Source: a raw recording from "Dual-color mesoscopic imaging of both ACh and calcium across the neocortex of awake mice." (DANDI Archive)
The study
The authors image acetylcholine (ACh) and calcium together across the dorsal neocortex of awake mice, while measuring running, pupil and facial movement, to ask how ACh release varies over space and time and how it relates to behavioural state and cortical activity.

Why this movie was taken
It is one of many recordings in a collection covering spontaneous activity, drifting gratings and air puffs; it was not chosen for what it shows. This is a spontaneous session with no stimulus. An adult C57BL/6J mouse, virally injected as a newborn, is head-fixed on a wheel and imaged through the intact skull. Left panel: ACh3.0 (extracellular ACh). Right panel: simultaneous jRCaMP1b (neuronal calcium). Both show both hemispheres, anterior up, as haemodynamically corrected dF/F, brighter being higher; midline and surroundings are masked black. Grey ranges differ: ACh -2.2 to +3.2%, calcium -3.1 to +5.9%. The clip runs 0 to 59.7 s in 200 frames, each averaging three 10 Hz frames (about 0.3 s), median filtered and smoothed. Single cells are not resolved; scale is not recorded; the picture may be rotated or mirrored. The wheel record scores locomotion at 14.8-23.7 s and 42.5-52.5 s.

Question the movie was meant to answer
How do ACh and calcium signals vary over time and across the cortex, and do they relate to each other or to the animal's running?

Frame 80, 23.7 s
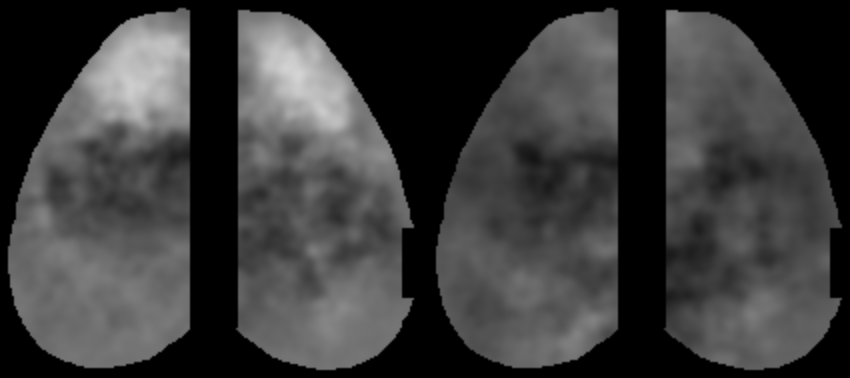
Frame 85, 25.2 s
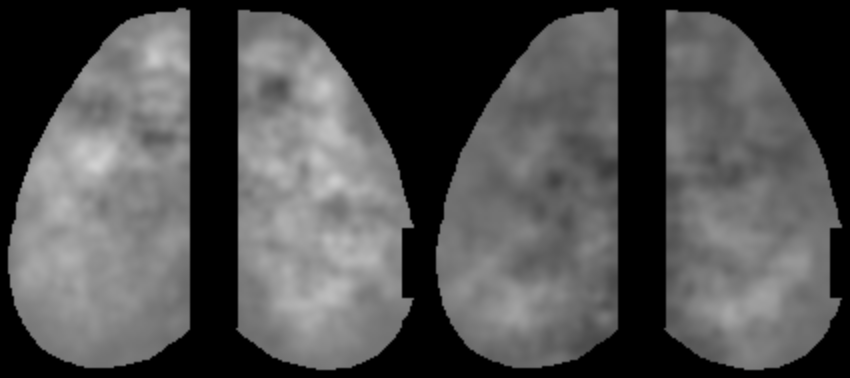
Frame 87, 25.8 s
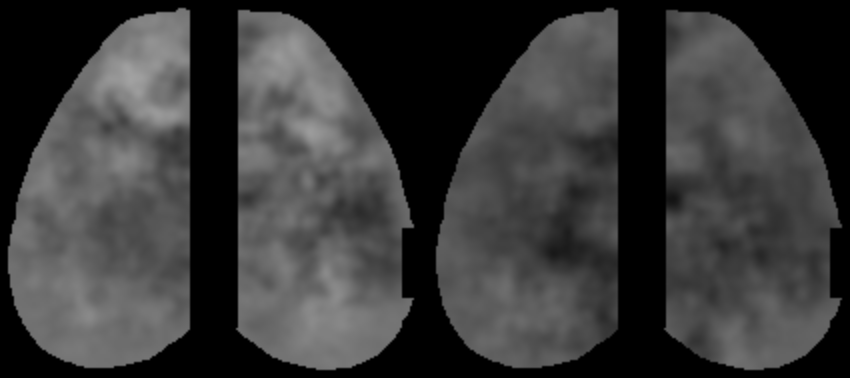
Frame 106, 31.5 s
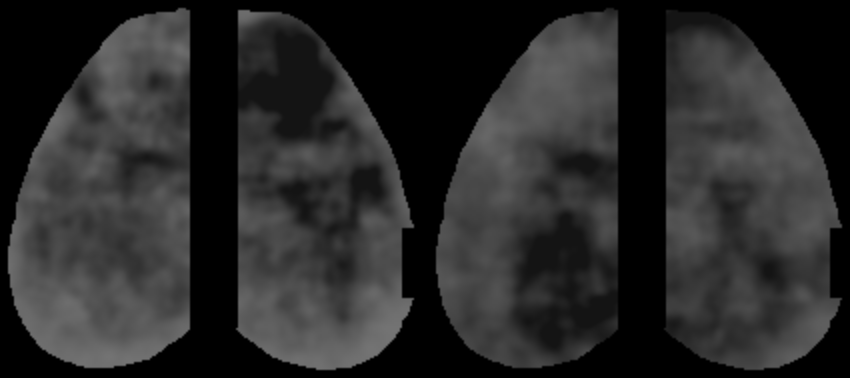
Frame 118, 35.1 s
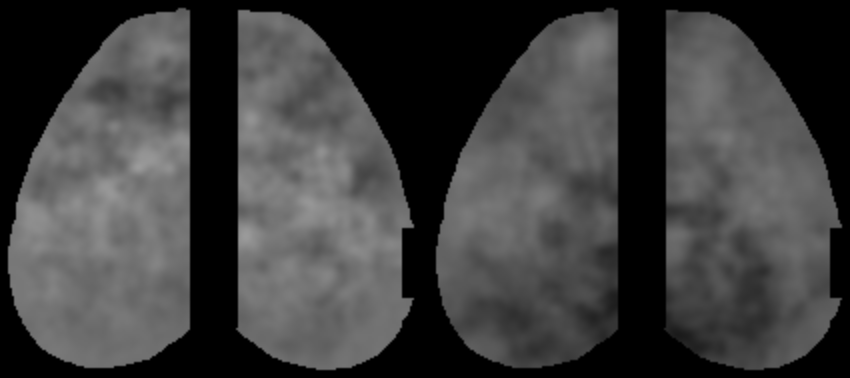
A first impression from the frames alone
Frontal ACh is strongest as the mouse slows to a stop, not at mid-run. Frames and notes: after the onset surge, frontal ACh reaches about 1.8% at 22.5-23.4 s and 1.4-1.8% at 51.0-51.6 s, just before both scored stops. The wheel then averages only 0.9 cm/s (21-24 s) and 0.7 cm/s (51-54 s), and calcium is falling or low. Frontal ACh collapses within about a second of each stop. A plain on-off running signal would give a plateau. Inference: cholinergic axons in motor cortex may carry a stopping, braking, posture or action-evaluation signal in addition to a running state. Alternatively, face movement or grooming may replace walking, or a late frontal blood-volume phase may lift the signal. Only two bouts are available, and three-second speed averages may hide small steps.

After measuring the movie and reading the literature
Late frontal acetylcholine peak as running bouts end
In one mouse, the acetylcholine signal at the front of the brain peaked near the end of both running bouts, but in only 2 of 3 comparable recordings did a frontal peak come near a run's end, and there it came just after it, so a "stop signal" is not shown.

The tests that would decide the claim cannot be run here: many bouts of varied length with full-rate wheel, face movement and the 395 nm control trace. The stop interpretation is therefore untested.

What is seen: in 2 of 2 runs of this mouse, ACh first surges over middle and lateral cortex and later peaks further forward on both sides. Frontal core ACh was 1.76% at 22.5-23.4 s and 1.83% at 50.7-51.6 s, against mid-run means of 0.95 and 0.90%, falling to 0.36 and -0.21% afterwards; the two late maps agree (r=0.80). Because I drew that core after seeing the map, I repeated it with simple anterior cuts; all four regions gave late above onset and mid-run in both bouts. Against 'strongest': single frames of the second onset equal the late peak, and the left hemisphere is highest at that onset.

The timing is loose. If speed held until an abrupt stop, the stops were at about 21.3 and 51.3 s (inference), so the first peak may follow most of the running. The peaks are 8.2 and 8.7 s after onset, in bouts of nearly equal length, so delay and stop cannot be told apart. In other2 one frontal measure also peaks 8.8 s after onset, mid-run; other3 and other5 show no clear peak at that delay.

Other movies give a mixed count. The raw pre-offset peak clearly repeats at 0 of 4 offsets. Front-minus-rest ACh peaks about 1.1-1.2 s after the scored offset in 2 of 3 movies, from two other mice; in one, raw frontal ACh does not rise. Over six offsets, frontal weighting near offsets exceeds random times (p=0.006, uncorrected over 27 variants), but that null cannot separate stopping from running. Frontal-weighted peaks also occur without wheel movement. My earlier example at 56.4 s in the same mouse was not frontal-selective and is withdrawn.

Best account, inferred: frontal ACh follows face, limb or postural movement and arousal that continue as walking ends; whisking outlasts walking by 1-3 s and cholinergic axons follow it. Residual blood or motion signal stays open: late-minus-mid maps resemble calcium (r=0.69, 0.42) and dark patches appear in both panels before the second peak, although the run template is falling then. Averaging could not make the peak; the haemodynamic correction could.

The source paper could not be opened. The nearest paper read reports anterior M2 calcium rising at spontaneous stops. What is left as new is an ACh version of that, in two bouts of one mouse.

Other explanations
(a) Stopping/transition ACh signal, about 17%. For: both main bouts; 4 of 6 offsets higher late than before in front-minus-rest; shift test p=0.006 (uncorrected). Against: 0 of 4 other offsets repeat the raw pre-offset peak; timing varies from before to after; other5 declines; peaks without stops. 
(b) Fixed delay from onset, about 13%. The main peaks lie 8.2 and 8.7 s after onset and the bouts last 8.9 and 10.0 s, so stop and delay cannot be separated. For: other2's core-minus-posterior maximum is at 23.7 s, 8.8 s after onset, while the mouse still ran. Against: other3 at that delay is weak (max 0.69 SD or less) and other5 is below its mean. 
(c) Residual haemodynamic or motion signal, about 15%. For: no 395 nm trace; shared late-minus-mid structure (r 0.69, 0.42); dark patches at the same place in both panels at frames 163-168, adjoining the frontal area, 0.6-2.1 s before the second late window; mid cortex dips in both channels at frames 80-82, which inflates front-minus-mid at 23.7 s; GFP alone changes about 1% at running onset under two-photon (PMC12119086). Against: run-locked calcium template is lower at the late peaks (0.43, 0.52 v 0.94, 0.85) and correlates -0.46 with frontal ACh in runs; fine ACh-calcium similarity does not rise clearly (0.30, 0.24 v quiet 0.26). 
(d) Chance placement of a within-run fluctuation, about 5%; about 6% by count, post hoc.

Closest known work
Nearest: PMC10120783 (opened): widefield calcium, further increase in the most anterior M2 nodes at spontaneous stopping, anterior M2 raised after the stop, read by its authors as a stop signal. Same place and time; differs: calcium, not ACh. PMC10238096 (opened): cholinergic axons over dorsal cortex, including secondary motor, aligned to walk offset; whisking outlasts walking; differs: axon calcium, no late frontal maximum in the passages read. PMC11281783 (opened): visual cortex cholinergic axons, binary run signal, no onset/pre-offset difference; differs: area and shape. PMC6457892 (opened): striatal cholinergic interneurons rise slightly before run ends; differs: striatum. PMC13251989 (opened): prefrontal ACh follows pupil and face; no running. PMC12119086 (opened): haemodynamic caution. PMC10661869 (source): could not be opened. Left as new: only a late frontal maximum of the ACh sensor near run ends, 2 bouts in one mouse.

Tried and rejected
Corrected from my first draft: the same-mouse event at 56.4 s (other6) was called frontal-selective; it is a surge over front and middle cortex and is withdrawn. I had also said no fixed-delay peak was visible in other2; there is one (23.7 s). 
Rejected: noise or one-sided artefact (left-right r=0.88, four-frame peaks); saturation; hand-drawn ROI as cause; uniform whole-cortex shift. 
Could the pipeline have made it? Averaging to 0.3 s and 2 px smoothing cannot create a 1.2 s, bilateral peak. The haemodynamic correction and uncorrected motion could, and are not excluded. Excerpting leaves 2 bouts of nearly equal length, which is why delay and stop are confounded. 
Template caveat: the run template contains real calcium activity, so it is not a pure motion test. 
Cannot be run here: full-rate wheel, face energy, 395 nm trace, ACh-insensitive sensor, many bouts of varied length.

